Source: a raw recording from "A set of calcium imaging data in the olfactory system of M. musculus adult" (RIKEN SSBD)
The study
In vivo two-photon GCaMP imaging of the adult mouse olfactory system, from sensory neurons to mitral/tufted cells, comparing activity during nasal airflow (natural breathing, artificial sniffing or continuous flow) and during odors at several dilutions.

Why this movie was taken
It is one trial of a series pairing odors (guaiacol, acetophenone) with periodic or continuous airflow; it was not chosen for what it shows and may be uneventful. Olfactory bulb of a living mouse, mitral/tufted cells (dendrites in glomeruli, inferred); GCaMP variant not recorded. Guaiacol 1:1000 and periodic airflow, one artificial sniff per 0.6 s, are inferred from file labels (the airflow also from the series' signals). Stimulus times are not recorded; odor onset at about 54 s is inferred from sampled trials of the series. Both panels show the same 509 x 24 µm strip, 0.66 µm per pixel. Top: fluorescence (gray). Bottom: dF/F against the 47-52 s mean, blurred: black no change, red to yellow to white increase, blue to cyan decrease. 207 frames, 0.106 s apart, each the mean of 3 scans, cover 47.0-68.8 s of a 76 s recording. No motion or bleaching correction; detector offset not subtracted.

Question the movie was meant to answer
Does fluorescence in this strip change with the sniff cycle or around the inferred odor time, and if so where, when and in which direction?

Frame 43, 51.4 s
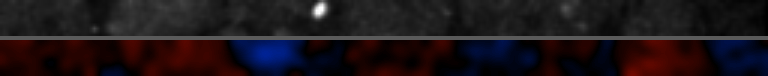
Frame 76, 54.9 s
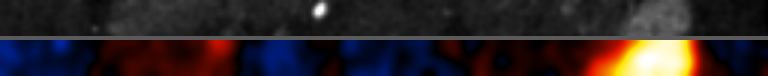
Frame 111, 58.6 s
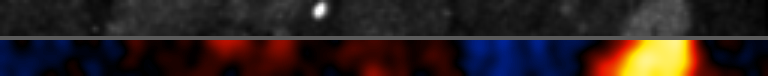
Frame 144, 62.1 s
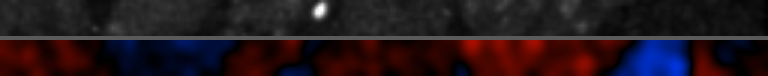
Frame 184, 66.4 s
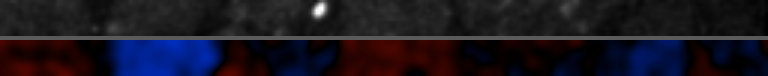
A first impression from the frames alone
Guaiacol reverses the sniff-phase order of two glomerular regions, and the old order returns at offset. Seen in the traces behind the notes: the stretch led the first glomerulus by about 0.05 s before odor and lagged it by about 0.05 s during odor, because the first glomerulus advanced about 0.07 s and the stretch was slightly delayed. Order returned with the first odor-free sniffs although the first glomerulus's swing kept shrinking. Inference: timing and amplitude are controlled separately. Relative latency could signal odor presence even in a glomerulus that also responds to airflow.

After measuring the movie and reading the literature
Odor swaps which of two bulb regions leads
In one strip of one mouse's smell centre, two of two guaiacol trials show one spot peaking earlier in each artificial sniff and a neighbouring stretch peaking a little later, so their order flips until the odor goes; this is mostly what adding an odor rhythm to a weakened airflow rhythm would give.

No airflow trace or blank valve trial exists among these movies, so absolute sniff latency and a pure valve effect are untested. All counts come from one strip, in two guaiacol trials with periodic airflow.

Every region of the strip follows the artificial sniff at 1.67 Hz before odor, each at its own phase. In single, non-overlapping sniffs, the stretch beside the far glomerulus leads the first glomerulus in 12 of 12 before odor, in 0 of 9 during guaiacol and in 12 of 12 afterwards, in both trials. The mean lag goes from -58 to +73 to -67 ms in this movie and from -42 to +53 to -60 ms in the repeat. The observation is real and repeats.

Most of the flip is an advance of the first glomerulus by about 72 ms. The stretch adds a delay of roughly 25-60 ms depending on the measure. Regions share frames, so averaging three scans or a fixed scan offset cannot reverse the order, and the mid glomerulus stays in place. The stretch's part is less secure. It survives subtraction of the dark gap beside it, but shrinks when a large share of the mid glomerulus is subtracted, and the reversal is lost when the border beside the first glomerulus is subtracted.

With continuous airflow, guaiacol pulses alone drive the first and far glomeruli strongly and the stretch hardly in rhythm. Adding that odor-only rhythm to half of the pre-odor airflow rhythm, using the far glomerulus as a clock, predicts the first glomerulus within 6 ms of its observed phase and predicts a reversal of 36-43 ms against 58-65 observed. It also accounts for the left region, whose mean falls while its phase advances. The model over-predicts the first glomerulus's swing by about a third to a half and leaves 20-27 ms of the stretch's delay unexplained. The half gain was chosen from three values, and the shared clock is an assumption.

When the odor leaves, the airflow rhythm resumes within 16 ms of its old phase, at about 40% of its swing in the first glomerulus. Timing and size dissociate descriptively, but separate controllers are not shown, and odor reporting by relative latency is speculation. In acetophenone the first glomerulus is silenced, so the pair has no order.

Odor phase shift on a mechanosensory rhythm is the titled subject of the probable source paper, which I could not open. The nearest paper opened reports a 62 ms odor advance of putative mitral cells, some overtaking tufted cells. This is a clean, repeated example of a known kind.

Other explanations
1. Valve or pressure artefact: for, no airflow trace and no blank valve trial, so it cannot be fully excluded; against, a common shift cannot advance G1, delay S and leave the mid glomerulus in place in the same frames. About 0.08.

2. Neuropil or scattered-light mixing contributing to S's delay: for, the delay shrinks with mid-glomerulus subtraction and the summation model leaves only about 20-27 ms of it unexplained; against, it is uniform across four sub-bands (columns 465-560: -47 to between -15 and +6 ms) and survives adjacent dark-gap subtraction. Light from G1 or the far glomerulus would pull S earlier than observed. About 0.3 for a material part of S's delay; near zero for G1.

3. Calcium waveform change without earlier activity: for, the odor waveform in G1 peaks early and decays long, and its over-predicted swing hints at saturation or adaptation; against, half-rise moves as far as the peak (73 against 79 ms). About 0.1.

4. Circuit delay of S (lateral inhibition moving its phase later): for, S's mean falls to 84-86% and its residual delay exceeds the model; against, the residual is small and sensitive to background. About 0.15.

5. Frame, averaging or drift artefact: not compatible with a reversible sign change in simultaneous regions in 2 of 2 trials.

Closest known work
Nearest paper opened: PMC7378796. In anesthetized mice, putative mitral cells excited by odor advance spikes from 268.6 to 206.7 ms after inhalation (about 62 ms), and some overtake putative tufted cells. Same: size and direction of G1's advance, and an order change. Differs: single-cell recording by cell type, no glomerulus pair, no offset return. Left as new: only the specific pair, its return at offset while swing is still reduced, and the fit by odor plus half airflow.

Iwata et al. 2017 Neuron (not found in PMC, not opened; known through): titled claim of odor phase coding on a mechanosensory rhythm; probably covers the general effect.

PMC8059884 (opened): glomerulus- and odorant-specific inhalation-linked glutamate latencies; no airflow-to-odor switch in the passages read.

PMC6597857 (opened): latencies and suppression under artificial inhalation, clean air included; no reversal in the passages read.

PMC8691435 (opened): honey bee glomeruli superpose air and odor responses; same idea of summation, different animal, no sniff phase.

PMC3027679 (opened): airflow rate reshapes rat bulb responses. PMC12236928 (opened): earliest-activated glomeruli carry odor identity. Neither passage shows this effect.

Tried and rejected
Tested frame duplication and sniff-frequency change, common clock shift, drift from a slightly wrong frequency (a check against 12), waveform through half-rise and peak, contamination from gaps and the mid glomerulus, sub-bands of S, non-overlapping windows and linear summation. My earlier view that summation fails for S and is untestable for G1 was wrong: with the far glomerulus as clock it predicts the reversal. My earlier comparison of G1-far lags as proof of odor drive is also dropped, since the pre-odor lag is similar. The residual-shuffle null was discarded. Searches for the source paper failed; quota then ran out.

